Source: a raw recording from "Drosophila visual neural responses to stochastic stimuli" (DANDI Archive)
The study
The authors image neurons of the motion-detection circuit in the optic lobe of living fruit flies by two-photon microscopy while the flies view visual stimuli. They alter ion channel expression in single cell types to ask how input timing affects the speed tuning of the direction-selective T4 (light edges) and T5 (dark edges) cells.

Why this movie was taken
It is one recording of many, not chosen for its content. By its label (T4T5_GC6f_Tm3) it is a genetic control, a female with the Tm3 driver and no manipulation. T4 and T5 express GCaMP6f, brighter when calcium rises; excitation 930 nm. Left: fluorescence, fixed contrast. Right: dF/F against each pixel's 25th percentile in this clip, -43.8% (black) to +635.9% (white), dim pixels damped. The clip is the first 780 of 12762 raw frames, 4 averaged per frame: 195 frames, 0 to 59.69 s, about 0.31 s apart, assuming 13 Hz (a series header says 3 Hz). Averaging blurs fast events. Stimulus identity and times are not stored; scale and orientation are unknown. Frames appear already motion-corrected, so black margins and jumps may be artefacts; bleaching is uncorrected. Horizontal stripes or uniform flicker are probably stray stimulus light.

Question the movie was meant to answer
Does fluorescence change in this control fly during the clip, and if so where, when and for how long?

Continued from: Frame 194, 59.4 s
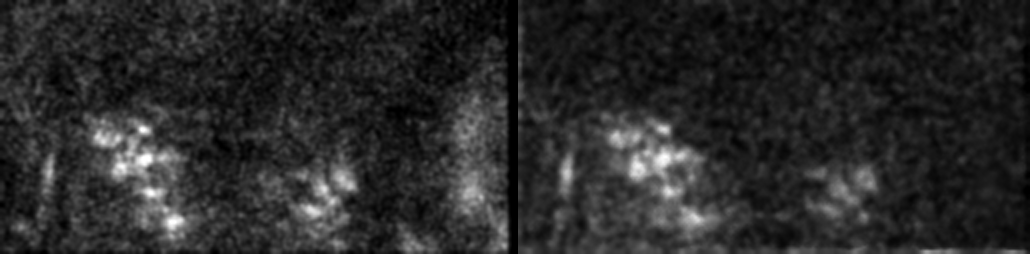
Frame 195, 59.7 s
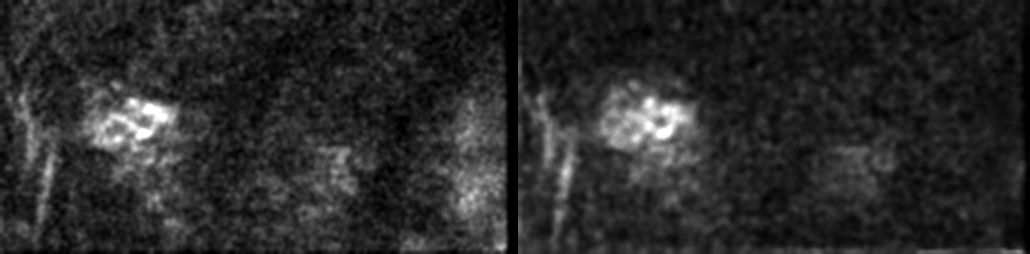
The fifth T4/T5 response keeps advancing inward and concentrates, much as the first sweep did at 11.7 s, exactly 48 s earlier. The chain of beads nearest the entry edge falls to faint remnants, while processes farther along gain calcium as a compact cluster, its brightest part a ring around a dark gap. Calcium therefore probably clears behind the moving feature as the next receptive fields are crossed. A ring lit at this same place at 11.7 and 23.4 s, so it is a stable structure, perhaps several terminals packed around an unlabelled or inactive profile.

The second group dims to weak haze, again as in the first sweep, so its early fading looks repeatable, perhaps because it samples the motion weakly or only partly in plane. The thin process near the bright spot stays put but is lit over a greater length, and another farther along brightens, which argues against tissue sliding. Activity is back in the band used by the first two sweeps, not the neighbouring one used by the reversed waves. This favours a repeated stimulus driving the same cells. The clip ends here, so the response's full duration and any arrival at the far border remain unknown.

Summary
T4 and T5 neurons compare delayed signals from neighbouring points in visual space and, from other work, depolarise most to their preferred motion direction, T4 to light edges and T5 to dark ones (PMC5582866). Calcium then enters, and GCaMP6f brightens. Here the population alternated between rest and brief, local responses. After a quiet start, a few processes and the weaker second group flickered at 8.0-10.5 s. From 10.8 to 12.9 s calcium travelled from one edge of the main group to the opposite border, with a weaker second group advancing in parallel. A second sweep took the same direction at 22.8-24.9 s. The third (33.2-35.7 s) and fourth (45.5-47.4 s) ran the opposite way, in a neighbouring parallel band. A fifth began at 58.8 s in the original direction and band, 48 s after the first, and was still advancing at the end. Sites dimmed in place as neighbours brightened, so cells were recruited in turn, probably as motion crossed retinotopically arranged receptive fields. An even background, equal in dim and bright tissue, rose with sweeps 1, 3 and 5 and fell with 2 and 4. This is probably stray display light, so the sweeps were probably light and dark edges in alternation, in one direction and then the other. Two other control flies show the same light schedule, with local responses at matching times, strong to the light phases and weak to the dark ones. This strongly favours visual drive over spontaneous activity.

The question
Yes, fluorescence changes clearly. The strongest rises occur in the main group and its nearby thin processes, with weaker, parallel rises in a second group and a brief gain of about a third to 40% in the steady patch. Responses span about 10.8-13.5, 22.8-25.5, 32.0-36.0 and 45.5-47.7 s, with a fifth from 58.8 s to the end; smaller events occur at 8.0-10.5, 36.3-38.8 and 56.3-58.5 s. Single sites last about 0.3-0.9 s and sweeps about 2-2.5 s. Separately, a uniform rise from about 8 to 26 s and 33 to 50 s, about 35% on the dF/F scale, is probably stray light and should not be counted as calcium. The frames at 12.3, 24.0, 33.8 and 46.5 s show activity; 0.0 and 42.5 s show rest. The movie answers where and when clearly, but duration only partly: averaging blurs onsets, the sampling rate is uncertain, and the last response is cut off. Edge polarity and direction remain inferred, because stimulus times are not stored.

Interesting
1. Opposite-going waves used neighbouring bands, not the same territory. Same-direction sweeps that were seen whole shared 81% and 56% of their area, opposite ones 2-24%. I am confident of the reversal and the separation. This fits axon terminals in adjacent lobula plate layers with opposite preferences; subtype-specific drivers and known motion directions would test it.

2. Each direction lit a strong band and a weaker companion. Read across the field, the order is first direction, reversed, reversed weak, first weak. This could be all four lobula plate layers seen with motion oblique to their preferred axes, but that is a guess. Motion along each cardinal axis, plus a neuropil stain, would tell.

3. Border and corner processes brightened with each of the three probable light stimuli, about 2.5 s before the edge cluster at 8.0 and 56.3 s, but just after it at 36.3 s, when motion reversed. They showed little or nothing at the matching stage of the dark sweeps. They may be T4 neurites whose receptive fields lie beyond those of the edge cells. Confidence is moderate, with three cases. Logged stimuli and receptive field mapping would test it.

